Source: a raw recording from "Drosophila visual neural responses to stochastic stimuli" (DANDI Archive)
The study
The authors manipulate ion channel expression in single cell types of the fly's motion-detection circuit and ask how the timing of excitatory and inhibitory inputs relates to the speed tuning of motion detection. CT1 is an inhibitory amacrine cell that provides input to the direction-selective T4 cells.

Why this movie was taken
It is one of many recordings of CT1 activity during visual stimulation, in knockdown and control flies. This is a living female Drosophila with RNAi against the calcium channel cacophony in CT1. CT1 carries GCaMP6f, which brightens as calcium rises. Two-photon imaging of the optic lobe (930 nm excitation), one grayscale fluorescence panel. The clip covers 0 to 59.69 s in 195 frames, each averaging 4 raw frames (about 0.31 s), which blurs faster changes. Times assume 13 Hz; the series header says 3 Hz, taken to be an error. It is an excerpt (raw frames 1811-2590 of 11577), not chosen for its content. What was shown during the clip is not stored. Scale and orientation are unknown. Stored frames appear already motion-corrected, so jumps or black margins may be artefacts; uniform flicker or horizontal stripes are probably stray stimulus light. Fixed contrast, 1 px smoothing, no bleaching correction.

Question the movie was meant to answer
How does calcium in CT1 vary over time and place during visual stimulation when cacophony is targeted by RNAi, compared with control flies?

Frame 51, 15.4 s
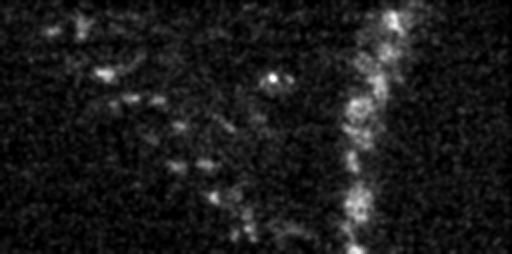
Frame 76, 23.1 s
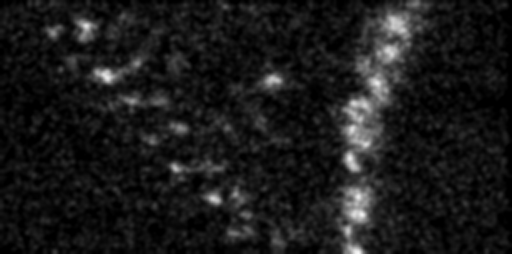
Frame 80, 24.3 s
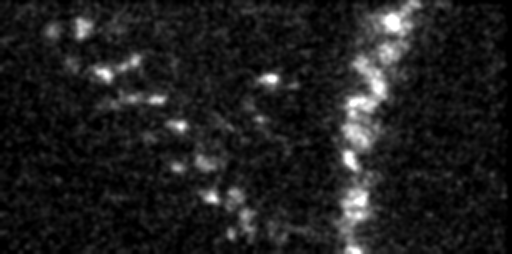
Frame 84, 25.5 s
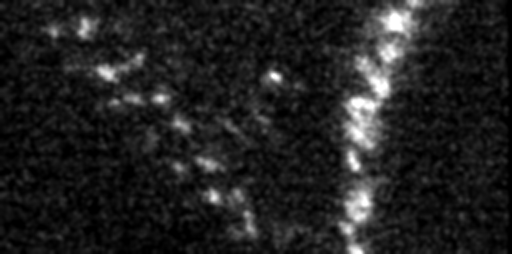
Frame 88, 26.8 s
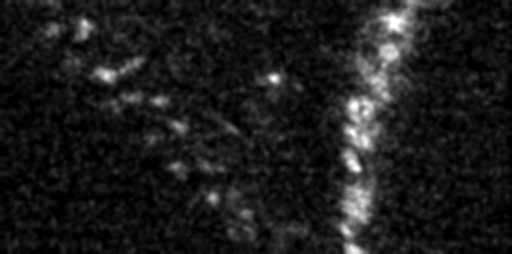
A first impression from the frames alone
A faint companion spot slowly separates from the isolated spot and travels toward the dense row. Seen: a small dim spot, not described in the notes, appears beside the isolated spot by about 8.3 s and recurs in many close-ups (13.5, 15.4, 18.5, 20.3, 23.7, 26.8, 32.3, 39.4, 43.7, 45.8, 47.7, 54.5 s). Judged by eye, its distance from the isolated spot grows steadily from about half to about one and a half ring-terminal diameters by 51 s. It bends toward the lower end of the row, then stalls. Before 8 s the isolated spot has a bulge on its upper, row-facing side, which may be the same object arriving. Noise would not give such an ordered path, and in-plane movement would carry both spots together. Inference: it may be an organelle or varicosity moving along a thin neurite, a budding or extending process, or a mobile autofluorescent granule. Alternatively, the section may be drifting in depth along an oblique neurite, whose cut end would then slide through the plane. That would make the spot a drift gauge the notes lacked and would weaken their argument against slow focus change.

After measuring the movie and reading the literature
A faint speck creeps through fly visual tissue
In one living fly brain, a small dim speck moved steadily away from a fixed bright spot for about 40 seconds, paused once, then stopped; this looks more like something travelling through the tissue than the microscope's focus drifting, but that was not proved and some slow drift is probably present too.

CT1 fills each column of the fly's optic lobe with a small terminal. In this cacophony-knockdown fly a sparse set of terminals lies to the left, a dense row to the right and one isolated bright spot between. The first reader saw a dim companion leave that spot. It is there: a bulge on the spot's upper right detaches by about 8 s and moves down and towards the dense row. Its distance grows from 10 to 38 display pixels, with a pause at 13-16 s and a stall from about 46 s. It stands out in 164 of 165 single stored frames, so averaging did not create it, and the bright spot and the frame barely move.

Is it moving cargo or moving focus? The deciding tests, a z-stack and a structural marker, are not available, and the one that could be run partly favours drift. Of 64 other puncta, 6, all faint, moved by more than 4 pixels, against 1 in a same-time control. Slow changes elsewhere also run in parallel with the spot, though equally with time. Slow depth drift is therefore probable, and the first reader was right that it weakens any claim of stable focus.

Drift does not easily produce this spot, however. A process slanting gently enough to shift 28 pixels under small drift would appear as a long streak; the companion is compact, with no signal ahead or behind. Judged by its elongation, the focus would have had to move about eight axial standard deviations. Yet puncta separated by five 32-frame windows match at 0.73, against 0.87 for odd and even frames taken together in time. This is an inference that assumes rigid tissue, a straight, evenly labelled process and puncta compact in depth; locally deforming tissue is not excluded. I put a locally moving object at about 55%.

The lack of a shaft argues against a budding process. What the speck is cannot be decided: it does not follow CT1's calcium, but equally faint fixed puncta hardly do either. A vesicle, organelle or autofluorescent granule would all fit.

It is one object in 1 of 6 movies; none of two other knockdown and three control movies shows one, where 18 of 20 synthetic movers were recovered. That says nothing about cacophony.

The dataset record does not mention it; the paper could not be opened. Slow, speed-changing vesicles are already documented in adult fly CNS axons (PMC5570280). What remains new is only an incidental sighting during calcium imaging.

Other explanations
1. Depth drift along an oblique process, about 28%. For: 6 of 64 other puncta shift by more than 4 px (6 of 30 faint) against 1 of 64 in the null; examples slide gradually: (189,103) about 8 px, (163,30) about 6 px, (281,138) about 5-7 px before returning to 1.8 (chosen because they had changed). PC2 of the rest of the image follows the spot (r -0.95; detrended -0.54), but it also follows time (-0.92). The late-minus-early pattern in the rest of the image follows the spot in untrained frames (r 0.93), equally with time (0.93; detrended 0.28). The spot dims and ends with a small return. Against: compact, streak-free shape; persistence near the noise baseline; slides 3-5 times smaller; the dense row's pattern does not follow (detrended r -0.38). Per-frame jitter along the path is not predicted by the rest of the image (r -0.04), while across the path it weakly is (r 0.21, p 0.014), perhaps residual registration. 
2. Local non-rigid movement of a process or its cut end, about 12%. For: a few faint neighbours shift. Against: the isolated spot, about 10 px from the early path, does not. Not excluded. 
3. Budding or extending process, about 4%. Against: no shaft. 
4. Noise, averaging or registration artefact, about 1%. Against: visible in 164 of 165 single stored frames; a whole-frame shift cannot move one spot 28 px relative to its neighbour. 
A cac RNAi effect is untested: one spot in one fly.

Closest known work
Nearest: PMC5570280 (opened, passages): Neuroglian vesicles live-imaged in giant fibre axons of the adult fly CNS; bright, slow retrograde vesicles often change speed, mostly 0.2-0.4 um/s. Same: compact puncta with changing speed in the adult fly CNS. Different: tagged cargo and known axon; here cargo, process and scale are unknown and the label is GCaMP6f. Left as new: only an incidental sighting of one such spot during functional imaging of CT1. 
PMC13202839 (opened, passages): dense-core vesicle transport in adult clock neurons, in explants. 
PMC4732301 (opened, passages): mitochondria in the adult wing nerve, up to 1 um/s; tracking stopped when a particle left the focal plane. 
PMC7318612 (opened, passages): axial motion of microns in mouse two-photon imaging changes synapse intensity; nearest to rival 1, but not a sliding spot. 
PMC8973892 (abstract only): autofluorescent granules in microglia affect live imaging.

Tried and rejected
First Gaussian tracker locked on to the bright spot; replaced by template subtraction. Late-minus-early projection jumps early because of noise shared with the training frames, so it is weak. Pixels with |r|>0.6 to spot distance: 4.9% against a random-walk 95th percentile of 4.5%, borderline for drift. Centroids along four other faint structures moved a few px with mixed sign (r with the spot 0.62, -0.62, 0.37, 0.60). Calcium co-modulation is uninformative: companion r with the row -0.06 and event ratio 0.98, but fixed faint puncta have median r 0.13 (range -0.09 to 0.53) and several with no event response. 
Could processing have produced it? Stored frames average 4 raw frames and my track averages 10 stored frames; that blurs about 1.8 px of motion and hides faster steps, and may smooth jumps, but the spot is seen in single stored frames. Upstream motion correction is whole-frame as far as known. A single plane cannot separate depth from lateral motion, and the excerpt hides where the spot came from and went. No speed in um/s is claimed because scale is not recorded.

